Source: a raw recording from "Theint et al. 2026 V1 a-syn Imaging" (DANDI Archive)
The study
Lewy body dementias involve alpha-synuclein aggregates in cortical neurons and impaired visual perception. The authors injected alpha-synuclein pre-formed fibrils, which seed aggregates, or a control solution into primary visual cortex (V1) of Thy1-jRGECO1a mice, then imaged spontaneous and visually evoked activity over the following months.

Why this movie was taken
It is one of many recordings for that comparison, not chosen for what it shows. Awake, head-fixed mouse 432, 4 months after injection (fibrils or control not stated), two-photon imaging in V1 at 106 µm depth. Left: jRGECO1a fluorescence (calcium indicator, brighter when neurons and their processes fire; does not report aggregates). Right: same field, dF/F against each pixel's 30th percentile in this clip, black 0% to white +68%; faint flickering grain is photon noise. By protocol, gratings in one of 8 directions were shown to the opposite eye for 1 s, with 3 s of gray between; onsets and directions are not in the file. The clip is an excerpt, 0 to 59.6 s: 150 frames about 0.4 s apart, each averaging 4 raw frames (10 Hz). Pixels are 1.1 µm. Frames are rigidly aligned and smoothed; motion in depth remains and bleaching is uncorrected.

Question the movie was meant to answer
Which cells or regions of this V1 field change in calcium signal during grating presentation, when, and how strongly?

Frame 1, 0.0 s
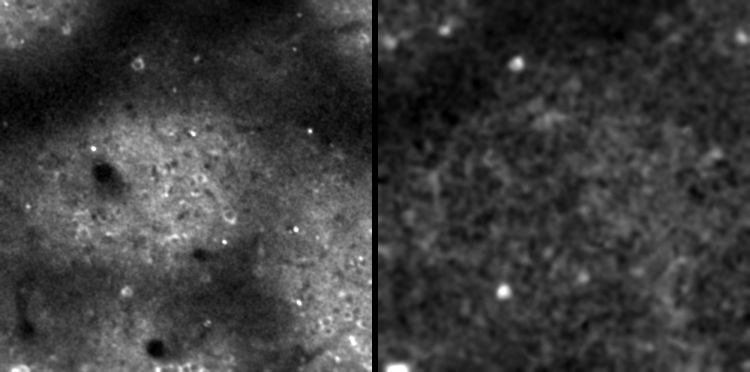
This is superficial V1, near the layer 1–2/3 border, in an awake mouse. Thy1 drives jRGECO1a mainly in excitatory pyramidal neurons, whose somata appear as small rings because the indicator is largely kept out of the nucleus. The haze between them is neuropil, the pooled signal of fine dendrites and axons. Blood vessels carry no indicator, so the round dark holes are probably vessels cut across, and the broad dim bands are probably shadows of surface vessels.

When a neuron spikes, voltage-gated channels admit calcium, which binds jRGECO1a and brightens it within tens of milliseconds. In Thy1-jRGECO1a mice viewing gratings, the signal then halves in about 110 to 180 ms on average [PMC6181368], so a burst can vanish between two frames here. In mouse V1, each grating direction usually recruits a sparse, scattered set of tuned cells. The recording asks which cells respond here; it cannot show aggregates or identify the injection.

At this moment the network is already active: neuropil is raised across the field, about 18% above its resting level. Two isolated somata within the dim bands, plus a stronger source at the field's edge, stand well above that, while most somata do not. Several compact bright spots in the fluorescence show no matching rise, so they are probably static indicator accumulations. With no stimulus timing, this activity could be evoked or spontaneous.

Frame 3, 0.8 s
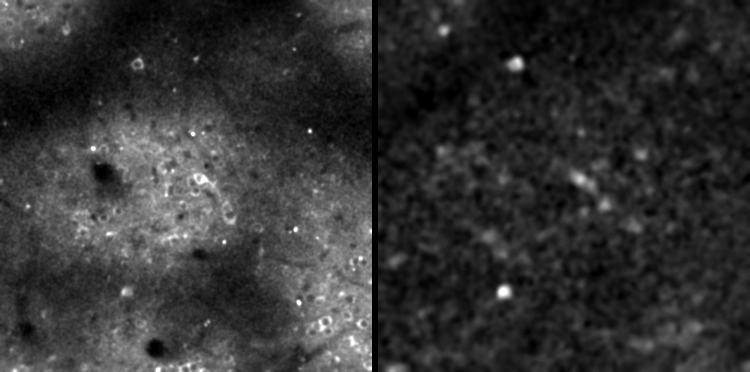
A neuron in the central patch probably fires a brief burst. Between 0.4 and 0.8 s one soma brightens sharply together with a short process pointing toward a neighbouring ring-shaped cell, as expected if spikes let calcium into the soma and a proximal dendrite together. The soma's outline was already in view at 0.0 and 0.4 s and the compact static spots around it stay the same, so a change of focus alone is a poor explanation. The plane does move slightly: a second faint outline appears beside the neighbouring ring at 0.4 s, and some weaker rises along that line may come from this.

Meanwhile neuropil, which had edged up at 0.4 s, falls by about a third of its rise across the field, and the strong source at the lower edge drops sharply between 0.4 and 0.8 s. Both fit waning activity. The two isolated somata stay high throughout, so they are probably still firing, because calcium from earlier spikes would largely have cleared. No broad, field-wide recruitment appears.

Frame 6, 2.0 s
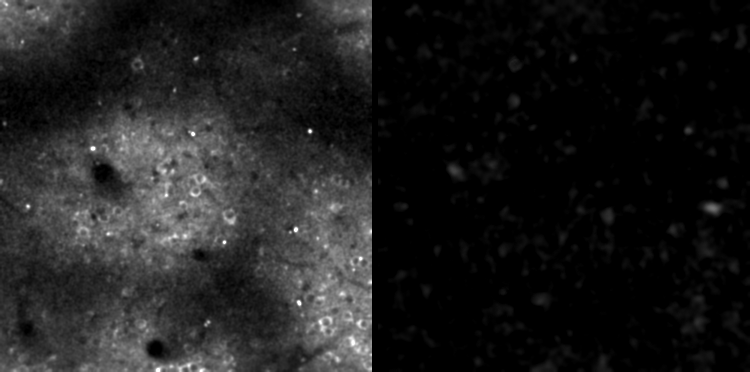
The network is settling: pooled neuropil activity fades across most of the field, falling most steeply after 1.2 s and lying at or near its baseline by 2.0 s. Many axons and dendrites losing calcium together would suggest falling shared input, perhaps after a grating or an arousal change, although movement in depth could contribute.

The two isolated somata fade on different schedules. The lower one drops sharply by 1.2 s, whereas the upper one peaks then and has lost most of its signal by 2.0 s, as expected if it stopped firing later and cleared its calcium. The central soma and its process lose most of their signal within 0.4 s. That is two or more half-decay times for this indicator, so a short spike burst explains it; the faint extra outline beside the neighbouring ring goes too, which shows that some movement accompanies it.

One source on the right rises from 1.2 s, is clear by 1.6 s and persists, so a cell there is probably active while the network quiets.

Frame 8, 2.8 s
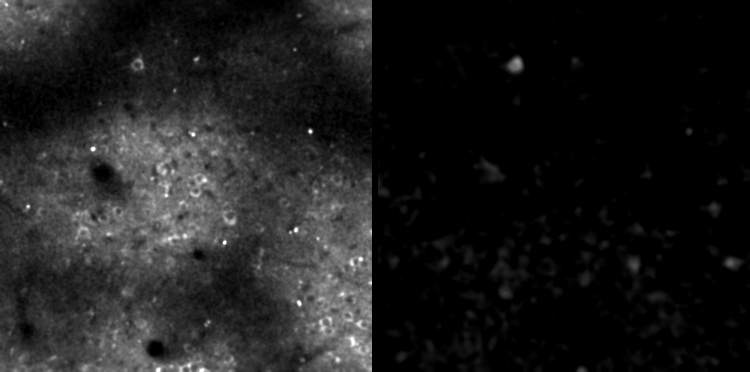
Activity passes between individual neurons rather than recruiting the field. The right-hand cell noted earlier peaks at 2.4 s, when a near neighbour rises too; both fall sharply by 2.8 s, so their brief overlap could mean shared input or coincidence.

As they fade, the isolated ring-shaped soma in the upper dim band, which had lost most of its signal by 2.0 s, becomes active again and is the strongest in the field by 2.8 s. Its ring brightens in place, so a second spike burst is likely. A second source appears at the right edge and a weaker one below the central patch, already detectable at 2.4 s.

Neuropil splits: it stays at or below baseline above, while weak patches rise below. Local input could do this, but so could tissue tilt or depth movement. The streak beside the large vessel-like hole is probably its shifting edge. This sparse pattern does not distinguish evoked from spontaneous firing.

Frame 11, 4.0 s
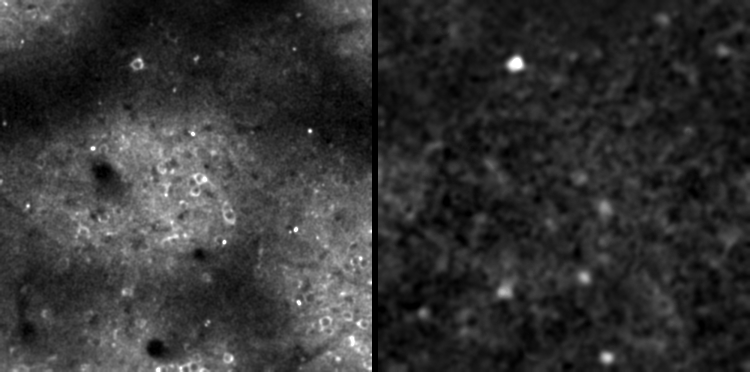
The local network is becoming more active: neuropil, below or near baseline at 2.8 s, rises by 3.2 s mainly through the middle and lower field, then more evenly, reaching the upper field by 3.6 s and holding. Many axons and dendrites gaining calcium together suggests shared input, from a grating or from arousal. The weak lower patches at 2.8 s were probably its beginning, though slow depth drift remains possible.

Only scattered somata stand out against this rise. The upper ring-shaped cell stays in place and is strongest at 4.0 s; with an indicator that halves in under 0.2 s, a signal lasting more than a second means it has probably kept firing. Two lower-left cells appear at 3.2 s and peak at 3.6 s; by 4.0 s one is weak and the other almost gone, the loss expected within 0.4 s once spiking stops. The lower isolated soma becomes active again at 4.0 s, together with a source below the central patch and others at its lower right and near the bottom edge. The lower-right ring there has also changed shape, so its signal may partly be movement.

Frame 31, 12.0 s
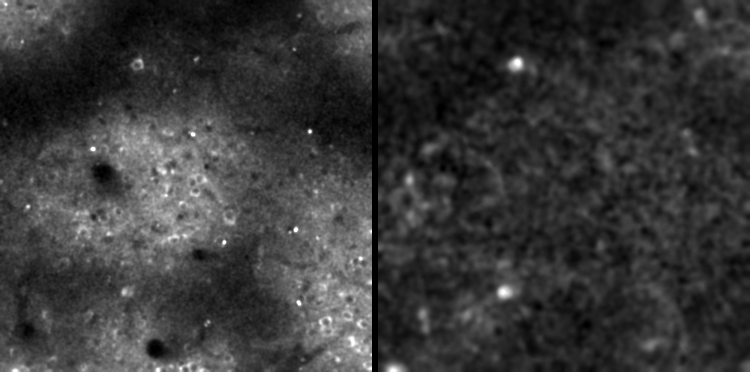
The network cycles twice between high and low: neuropil declines after 4.0 s to a trough near 5.6 s, is high again at 8.0 s, collapses by 8.8 s, stays mostly low with a small rise at 9.2 to 9.6 s, drops below baseline at 10.8 s and climbs from 11.6 to 12.0 s. Highs at 4, 8 and 12 s match the 4 s grating cycle, so evoked input is plausible. Without onsets, arousal or rhythmic movement remains possible.

Different neurons dominate within the cycle. The upper ring-shaped soma fades by 8.8 s and the lower-middle one by about 9.2 s. A lower-left cell is strong at 9.6 to 10.0 s, dips, then recovers with a neighbour at 11.2 s. As that pair falls by 12.0 s, the upper and lower-middle somata return, in place, so they probably fired again. The pair's quick loss needs only an end to spiking, but the altered central rings and the arc-like edges near the large vessel-like hole show that a depth shift also occurred.

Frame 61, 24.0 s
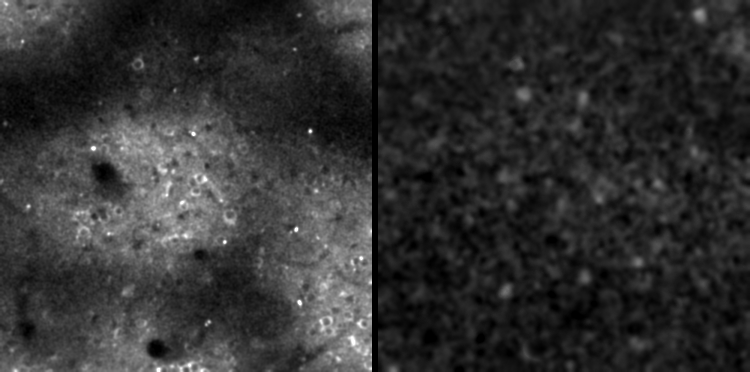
The network again swings from high to low and back over about 4 s, with highs at 16.0, 20.0 and 24.0 s that strengthen the match to the grating cycle. Neuropil drops from its high at 20.0 s to below baseline by 20.8 s, stays low at 21.6 s and recovers mainly from 23.2 to 24.0 s. The drop is fast, but calcium clearance can produce it, because jRGECO1a halves in under 0.2 s in these mice; depth movement or stray screen light could still contribute.

Single cells keep their own timing. The upper ring-shaped soma, strongest at 20.0 s, outlasts the neuropil and is nearly gone by 22.0 s. A central-patch soma, active earlier at about 18 s, lights up in place again between 21.6 and 22.4 s while the surroundings are quiet, and fades by 24.0 s, as expected from a spike burst followed by calcium clearance. The brief source beside the large hole is probably movement.

At 24.0 s the upper and lower-middle somata are much weaker than at 12.0 s. Different grating directions or trial-to-trial variability could explain this.

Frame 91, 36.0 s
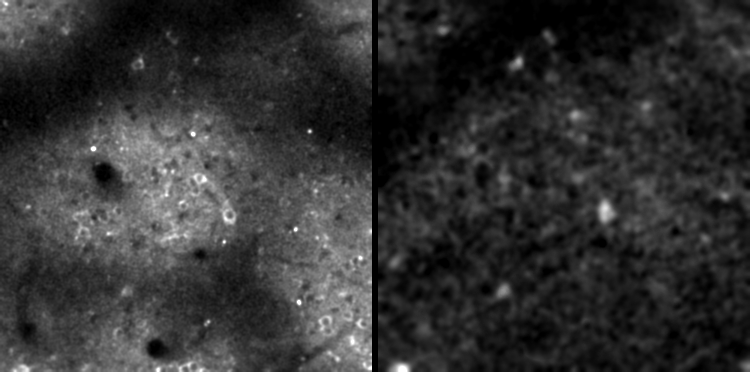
The network keeps its roughly 4 s alternation, with highs at 28.0, 32.0 and 36.0 s, which strengthens the case for grating-driven input. The high at 28.0 s is confined to the middle and lower field; above, neuropil lies at or below baseline for most of 26.8 to 31.2 s and nearby static spots lose about a quarter of their contrast, so a local depth shift probably hides activity there. Neuropil then falls to a deep field-wide low at 33.6 s and recovers from 34.4 to 36.0 s, lower field first. Evenly added screen light should lift dim areas most, so it cannot explain that recovery alone.

Single cells fire within this. The upper ring-shaped soma is strong at 24.4 to 25.2 s. A soma right of the central patch gives one of the clip's strongest bursts at 27.2 to 27.6 s and largely clears by 28.0 s. Three lower-field neurons and a source at the bottom-left edge are active at 32.0 s and weaken by 33.6 s. The upper ring-shaped soma, at rest from about 26.4 s, is strong again by 35.2 s, so it has probably fired anew. A soma at the central patch's right flank brightens at 36.0 s. Nearby rings sharpen and spots in the upper field weaken then, so movement may alter its response.

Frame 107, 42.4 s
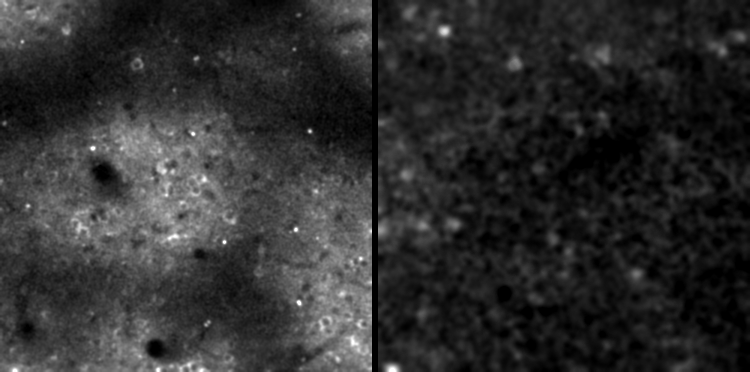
The network quiets, then shows two comparable rises: neuropil, high at 36.0 s, is at or below baseline from 37.2 to 38.4 s, rises at 40.0 to 40.4 s, falls by 40.8 s, and rises again at 42.4 s, strongest in the upper field. The first rise keeps the timing of a 4 s cycle; the second, at least as large, does not fit it and may be spontaneous or arousal-related.

The upper ring-shaped soma and another ring-shaped cell about 50 µm away alternate: the second cell dominates at 38.4 to 39.6 s, both are moderately raised at 40.0 to 40.4 s, the second leads again at 40.8 s and the first by 41.6 s. Both rings can be seen together at 40.4 s, and two static spots near them do not brighten or fade with either cell, so different firing is more likely than a focus swap. This indicator clears quickly enough for such exchanges within 0.4 to 0.8 s.

A central soma peaks briefly at 40.4 s, and a lower-left soma brightens by 41.6 s and fades over 0.8 s, compatible with short spike bursts. The right-flank soma peaks at 36.4 s, rises again more weakly at 38.0 s and has largely faded by 38.4 s.

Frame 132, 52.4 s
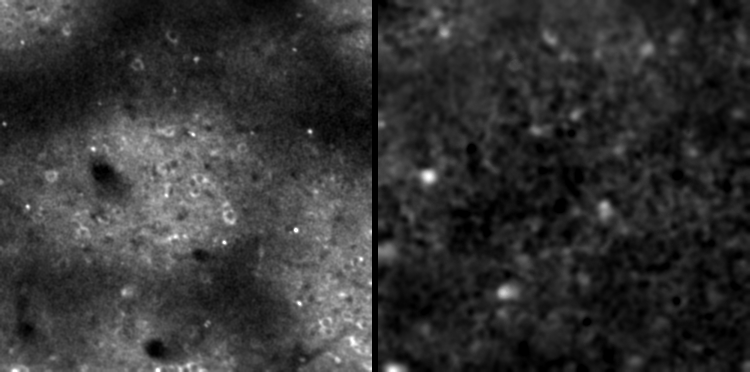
The network swings more shallowly and less regularly. The high expected at 44.0 s is weak and an off-cycle one comes at 45.6 s, but neuropil is high at 48.0 s, falls to about baseline in the middle and lower field by 50.0 s and is raised nearly everywhere by 52.0 to 52.4 s, which again fits a 4 s grating cycle. The upper field stays raised throughout, so slow depth drift or tilt probably lifts its signal.

The lower-middle soma, at rest at 42.4 s, is active at 44.0 to 44.8, about 47.2 to 48.4 and 50.4 to 52.4 s. It therefore fires near most expected highs but also through the 50 s trough, so it does not simply follow neuropil. Its drop between 48.4 and 48.8 s is fast, yet within what this indicator's decay allows. The upper ring-shaped soma is strong at 42.8 to 43.2 and 45.6 to 46.8 s, and weaker at 49.2 to 49.6 s.

A ring-shaped soma left of the large hole brightens at 50.4 s, loses over half its signal within 0.4 s and is strong again at 52.4 s. Several static indicator spots dim at 50.0 to 50.8 s and again at 52.4 s. Since these probably do not report firing, the plane has likely shifted, so this cell and the newly crisp right-flank ring may partly be focus changes.

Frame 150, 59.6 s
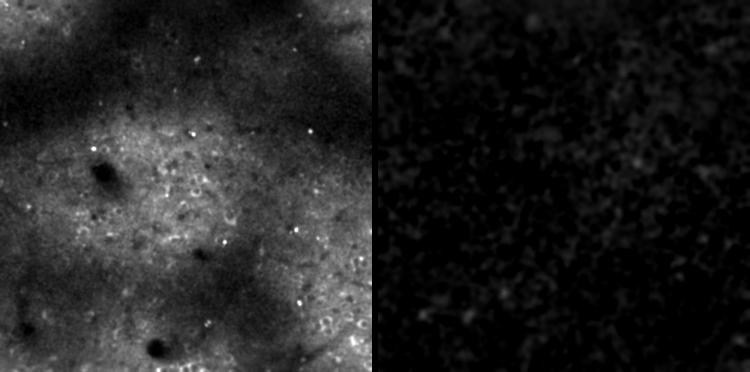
The network drops from a high state into one of its most extensive lows and has barely recovered when the clip ends. Neuropil, raised by 56.0 s, falls to about baseline by 56.8 s and is below it nearly everywhere at 57.2 to 57.6 s, sparing the upper edge. The high at 56.0 s fits the 4 s cycle. The partial rise at 58.0 to 58.4 s, which subsides by 59.2 s, does not, and the rise expected near 60 s is at most beginning.

The upper ring-shaped soma has its last burst at 54.0 to 54.8 s and is back at rest by 56.0 s. The ring-shaped cell above it is bright at 52.8 to 53.6 s, quiet while the upper soma fires, and bright again at 55.6 to 56.4 s. The lower-middle soma is active at 55.6 to 56.4 s and then declines. A third, higher ring brightens only at 57.6 to 58.0 s. The two nearer rings stay faintly visible and the static spots beside them stay sharp, so these successive signals probably reflect different cells firing, not one focus change.

Overall, neuropil and the lower-middle soma rise repeatedly on a cycle matching the gratings, while other somata fire on their own schedules. Without onsets and directions, tuning remains unresolved.

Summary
In superficial V1, spikes admit calcium that brightens jRGECO1a in pyramidal somata, while neuropil pools the signals of many fine axons and dendrites. Neuropil rose and fell with a clear 4 s period: highs came at or within 0.4 s of every multiple of 4 s from 0 to 56 s, although those at 28 s (middle and lower field only) and 44 s were weak. Off-cycle highs came at 42.4 and 45.6 s. The deepest lows were at 10.8, 21.2, 33.6 and 57.2 s.

Against this, a few scattered somata came and went. The lower-middle soma was active near most of these highs. The upper ring-shaped soma kept its own timing: bright at 0 to 1.6, 2.8 to 5.6, 6.4 to 8.0, 11.6 to 14.0, 20.0 to 20.4 and 24.4 to 25.6 s, at rest from about 26.4 to 34.8 s, then intermittent until a last burst at 54.0 to 54.8 s. Depth movement is real but does not account for all of this: static spots near the upper soma weakened at 26.8 to 30 s, yet the soma stayed at the same resting level when they recovered.

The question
Partly. Neuropil across the field and the lower-middle soma change with the period of the gratings. The same period appears in three other grating recordings and not in two made before a black screen, and the contrast of static spots does not follow it, so grating-driven input is the likeliest cause. Added screen light is not enough, because brighter tissue gained over twice as much as the dimmest. Neuropil highs reached about 7 to 21% above baseline, while the strongest somata exceeded the +68% display limit. Other cells, including the upper, right-hand, central and lower-left somata, fired without clear locking, which tuning to particular directions or spontaneous activity could both explain. Without onsets and directions, individual responses, latency and tuning remain unresolved, and one clip cannot speak to fibril effects.

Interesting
1. Neuropil follows the 4 s cycle more reliably than most somata. In other work on mouse V1, neuropil responses to gratings were also more reliable than those of neighbouring somata, and stimulus-independent neuropil changes were coherent over long distances [PMC5519560]. I am fairly confident the rhythm is stimulus-driven and unsure whether the off-cycle highs reflect arousal. Aligning to stimulus onsets, with pupil, running and a calcium-independent reference fluorophore, would separate these.

2. The upper soma alternates with another ring-shaped cell about 50 µm away (38 to 42 and 52 to 56 s). Both rings stay faintly in view and nearby static spots do not follow either, so different tuning or competing activity is more likely than a focus swap (moderate confidence). Known grating directions and fast volumetric imaging would test this.

3. Compact bright spots persist in the fluorescence throughout, mostly without matching dF/F rises. jRGECO1a accumulates in lysosomes in Thy1-jRGECO1a mice [PMC6181368], so these may be indicator deposits; lipofuscin is an alternative. I am fairly sure they do not report spiking, but unsure what they are. Emission spectra and post-mortem LAMP1 and phospho-alpha-synuclein staining, in fibril and control mice, would identify them.

